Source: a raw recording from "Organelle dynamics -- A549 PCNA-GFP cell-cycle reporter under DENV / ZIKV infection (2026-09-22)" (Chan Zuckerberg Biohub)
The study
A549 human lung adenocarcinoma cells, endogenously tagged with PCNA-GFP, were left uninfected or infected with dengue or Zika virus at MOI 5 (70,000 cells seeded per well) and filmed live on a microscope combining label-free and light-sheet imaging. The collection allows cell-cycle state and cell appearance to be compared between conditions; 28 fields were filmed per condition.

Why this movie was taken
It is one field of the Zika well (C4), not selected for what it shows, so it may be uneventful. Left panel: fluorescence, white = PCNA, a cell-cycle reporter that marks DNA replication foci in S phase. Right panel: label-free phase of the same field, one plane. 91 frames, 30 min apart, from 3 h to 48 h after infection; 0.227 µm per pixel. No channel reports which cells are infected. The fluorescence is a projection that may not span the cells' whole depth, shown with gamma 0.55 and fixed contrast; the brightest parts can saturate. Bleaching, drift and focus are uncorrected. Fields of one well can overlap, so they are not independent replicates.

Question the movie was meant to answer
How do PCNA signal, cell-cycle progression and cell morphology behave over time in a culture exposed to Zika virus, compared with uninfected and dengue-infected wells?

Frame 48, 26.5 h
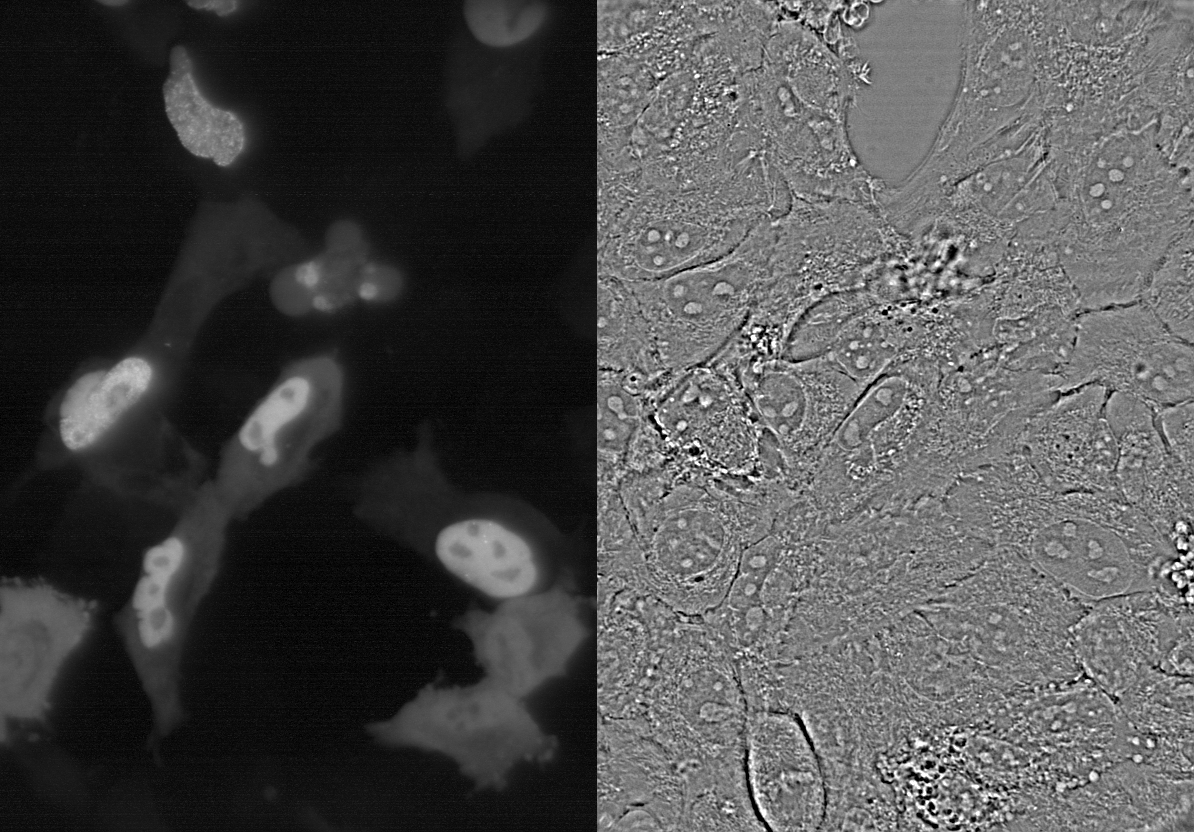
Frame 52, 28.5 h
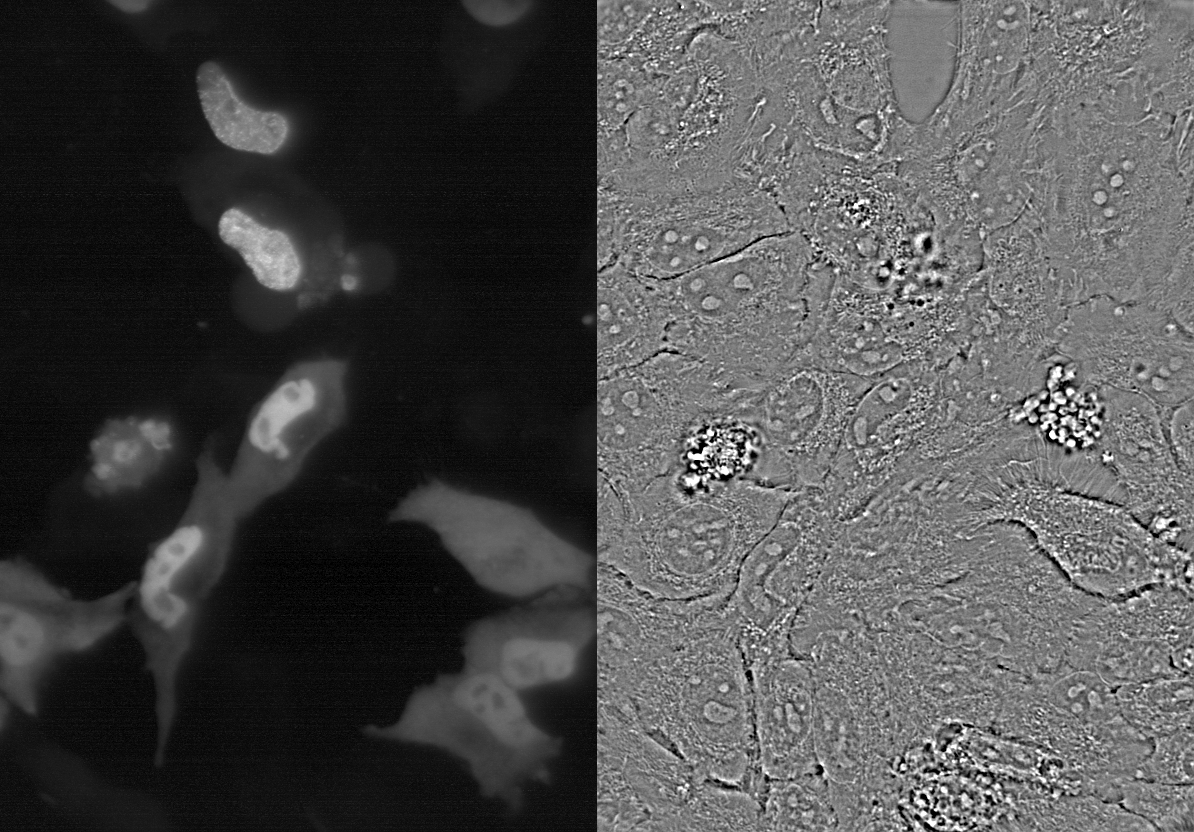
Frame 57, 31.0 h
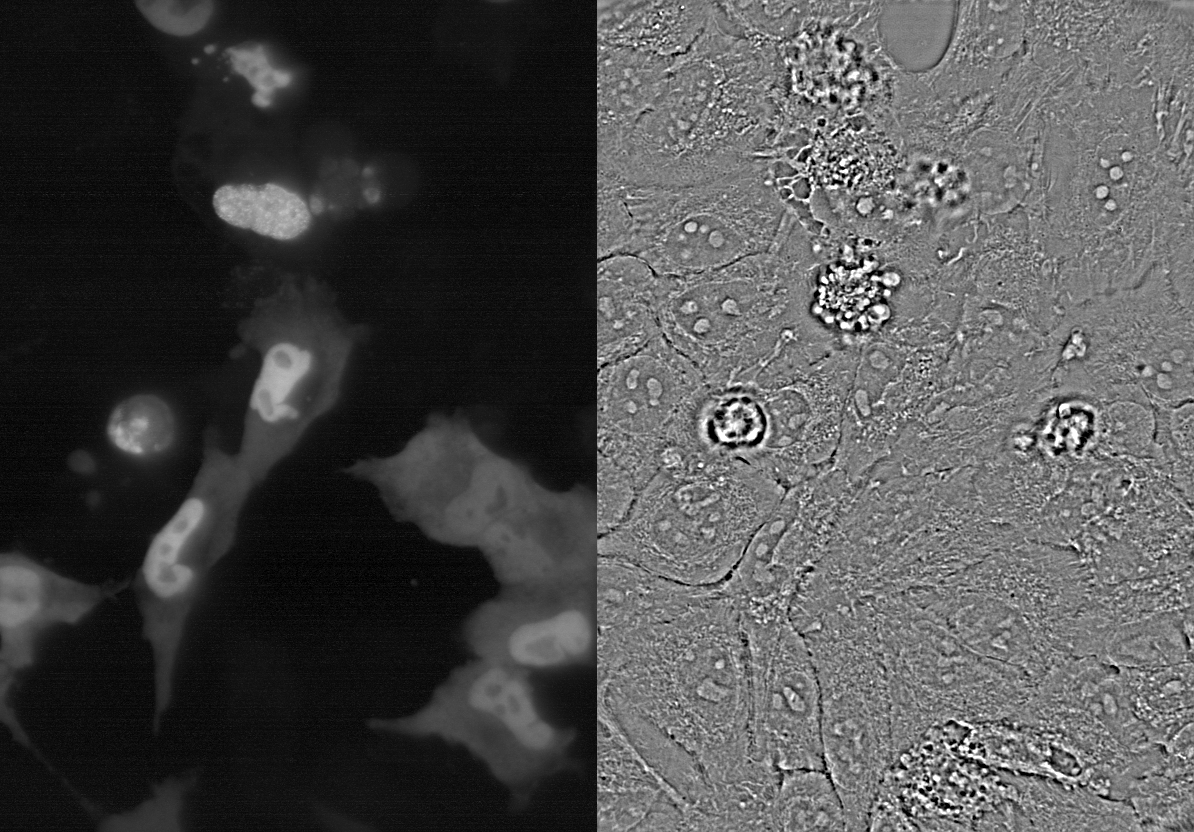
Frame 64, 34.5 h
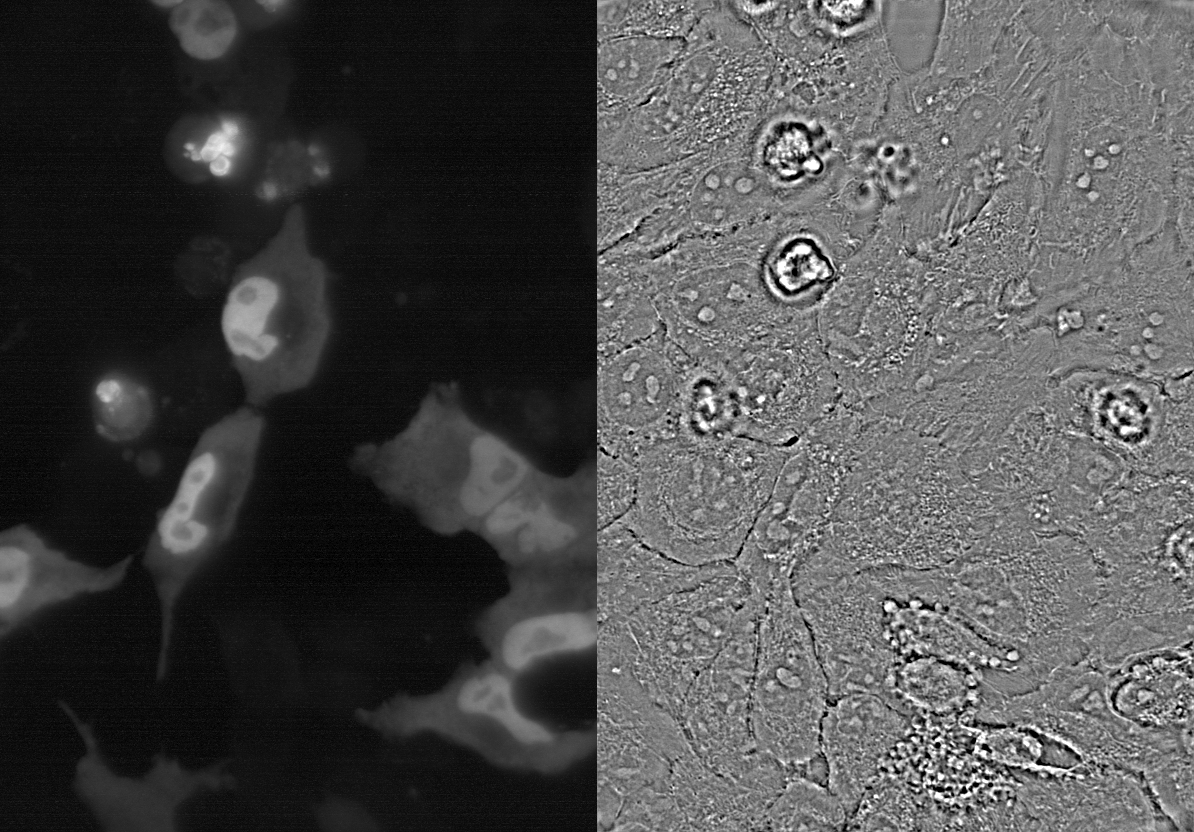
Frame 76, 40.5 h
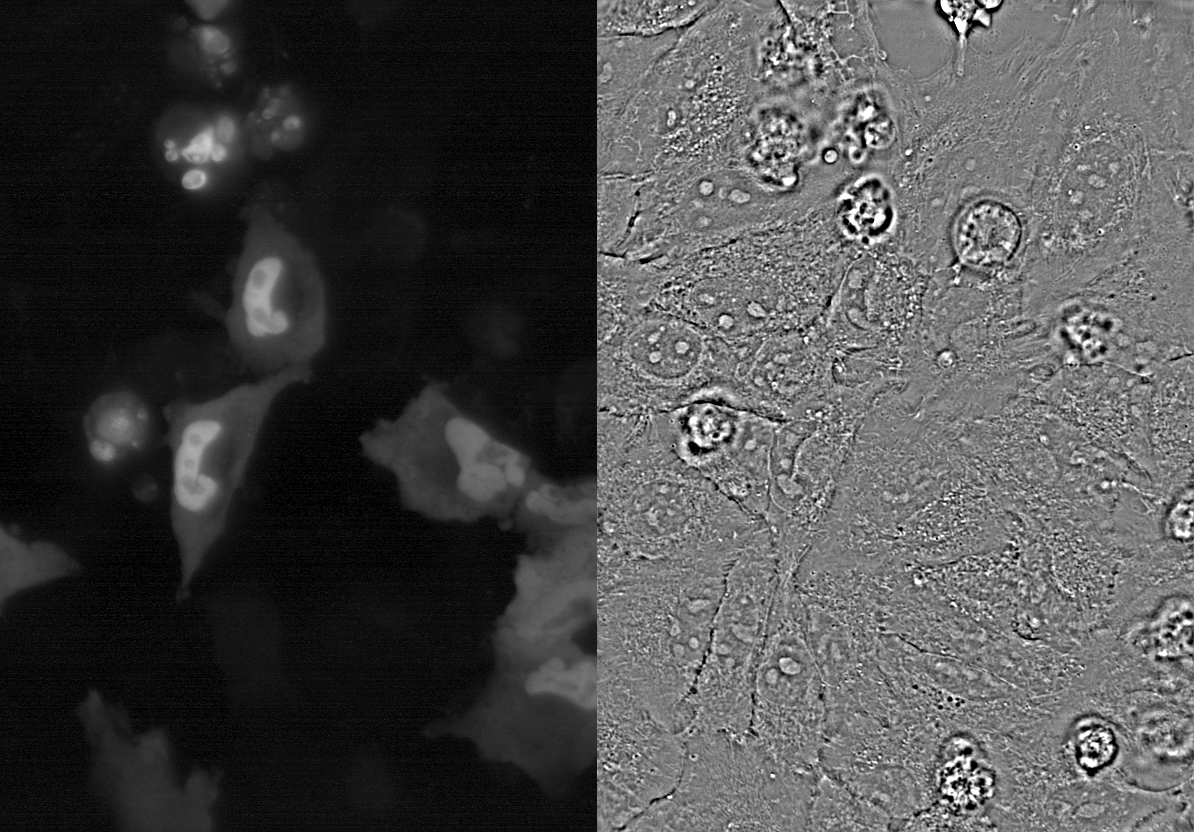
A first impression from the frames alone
Sister nuclei bend progressively into C shapes around a persistent PCNA-poor juxtanuclear zone. Seen: from about 26 h the lower nucleus, and by about 32 h the upper one, curves around a cytoplasmic zone darker than the surrounding PCNA-GFP. The zone lies on the same side in both cells. It persists for many hours while both cells move and change shape, so simple cell stretching explains it poorly. Known: Zika builds dense perinuclear ER replication factories, and a packed organelle mass could exclude a soluble protein. Inference: the zone may be a label-free sign of a viral factory that mechanically indents the nucleus. An enlarged Golgi/centrosome region or a vacuole is equally possible. If confirmed, nuclear curvature plus PCNA exclusion could mark infection in this unmarked dataset.

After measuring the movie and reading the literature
Zika-well nuclei curve around a PCNA-poor body
In a Zika-exposed culture, both of two sister cells develop a patch beside the nucleus that holds about half as much of a soluble fluorescent protein as nearby cytoplasm, with the nucleus curved around it; this resembles a viral compartment already described in stained Zika-infected cells, but no infection stain was available and my automated comparison did not separate Zika from uninfected wells.

Limits first. No stain identifies infected cells, ER, Golgi or centrosome, and z-slices are unavailable. The one automated comparison across conditions failed to separate Zika from mock: late nucleus-frames with a dip above 0.1 made up 0.63, 0.60 and 0.50 in three Zika fields, 0.61 and 0.76 in two mock fields and 0.50 in dengue. That score also misses a visible case and counts neighbouring cells, so it neither supports nor disproves specificity.

What is seen concerns two cells born near 12.5 h. In 2 of 2, a patch depleted of PCNA-GFP lies beside the concave side of the nucleus from about 28.5-29.5 h. On four hand-placed linearised profiles the signal falls to 36-45 units and rises again to 68-83 further out, a 41-51% dip. In single-plane phase a finely textured, granule-edged body occupies the same place. An incomplete projection could in principle darken such a patch; the phase counterpart makes this unlikely but does not exclude it.

Progressive bending holds in one of the two. The lower nucleus's concavity deepens from 2.0 to 4.8 um after frame 39. The upper one fluctuates, with its deepest median value in the first bin, and its dip falls to 0.15 at frames 79-86. Both were lobed or notched soon after mitosis, before the zone was visible, and lobed nuclei occur in mock fields. Curvature alone is therefore no sign of infection.

By eye, unblinded, similar zones occur in 2 of 2 other Zika fields, which share the well and may overlap: two cells in 0031, one with a ring-like phase body in the nuclear hollow, and several uncounted zones in 0087. I saw none convincing in 2 of 2 mock fields, but some bright mock cells were saturated in my views. Dengue is uninformative: few cells were suitable and a granular mass lies beside one nucleus.

The leading explanation, about 60% and inferred, is the compact Zika replication compartment. The nearest paper opened, PMC8699624, describes it in stained SNB19 cells with a concave, 'bean-like' nucleus. The main rival, about 28%, is a Golgi and centrosome region in a recess of an already misshapen nucleus. Virus as cause, packed ER as the excluding material and mechanical pushing are all untested.

The record reports none of this. The geometry is known; what remains new is only a live, unlabelled example in A549 sisters. The deciding test is NS3 or dsRNA, ER, Golgi and pericentrin staining at 32-44 h, with matched mock cells.

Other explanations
(1) Ordinary or enlarged Golgi/centrosome region in the recess of an already lobed nucleus, about 28%. For: lower nucleus lobed from birth; lobed or kidney-shaped post-mitotic nuclei also occur in mock 0134 (frames 42-66) and 0028 (44-54); automated dip is high in mock. Against: those mock nuclei showed no comparable dark round zone at stretched contrast, and the Zika-well zones became visible about 16 h after division. Needs Golgi/pericentrin stain; not excluded.
(2) Organelle clustering from stress in a dying culture, not viral compartment, about 8%. For: many neighbours die and the upper cell fragments near 46 h (movie sheets). Against: both cells stay spread and moving for many hours with the zone.
(3) Vacuole or fluid inclusion, about 2%. Against: textured, no sharp refractile boundary in phase.
(4) Projection, thin cytoplasm or stretching, about 2%. A projection that does not span the cell could darken a region whose cytosol lies outside the slab, and could hide part of a folded nucleus. Against: the single-plane phase, a separate reconstruction, shows the concave nuclear outline and a body at the same place, and PCNA rises again beyond the zone. Not fully excluded without z-slices.

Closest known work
PMC8699624 (opened at matched passages) is nearest: in Zika-infected SNB19 cells the ER condenses into one compartment beside the nucleus, toroidal in 60% and spherical in 19% of infected cells at 24 h, and the nucleus is 'typically distorted into a concave bean-like shape'; a Puerto Rican isolate and DENV2 were similar, DENV later (48 h). Same: juxtanuclear body, concave nucleus. Differs: stained, infection confirmed, other cell line; here unlabelled live A549, PCNA exclusion, one sister pair.
PMC13517270 (opened at passages): NS3 alone builds a similar compartment; only MR-ZIKV consistently gave a discrete toroid, in tension with PMC8699624; the strain here is unknown. No nuclear-shape passage found with my terms.
PMC10754076 (opened at passages): live ER imaging of main replication compartments, 50-300 um2; no nuclear bending found. I did not measure zone area.
PMC5915449 (opened at passages): perinuclear Zika factories in Vero from 12 h, DENV-2 evenly distributed; no deformation passage shown.
PMC10766649 (opened at passages): SUN2 and flavivirus replication, includes A549; no nuclear-indentation passage shown.
PMC8435300 (abstract only, not opened): viral factories in glioblastoma cells by electron tomography.
Left as new, if confirmed: exclusion of a soluble endogenous protein as a live time course in both sisters.

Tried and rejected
Basin detection: missed the visible main-movie zones and picked nucleoli; its positive control failed, so discarded.
Ray-dip and solidity score in six movies, late frames 45-91. Fraction dip >0.1: main 0.63, Zika 0087 0.60, Zika 0031 0.50, mock 0028 0.61, mock 0134 0.76, dengue 0.50. Median dip: 0.194, 0.149, 0.105, 0.159, 0.302, 0.108. Both dip >0.1 and solidity <0.85: 0.45, 0.26, 0.02, 0.17, 0.31, 0.16. Early (1-43) both: 0.09, 0.28, 0.05, 0.02, 0.17, 0.14. So neither a Zika excess nor a consistent late rise in Zika fields is shown. These are nucleus-frames, not independent cells; neighbouring cells and clusters inflate the score, and it missed the visible 0031 zone at frame 73 (dip 0.00), so it is a failed test rather than proof of no difference.
Galleries: bright mock cells saturated; re-viewed at other contrast, where the mock 0134 cluster at frames 84-91 stayed saturated and cannot be judged.
Dengue: few bright cytoplasms; a large granular mass lies beside one nucleus in phase at frame 50, so absence is not established.

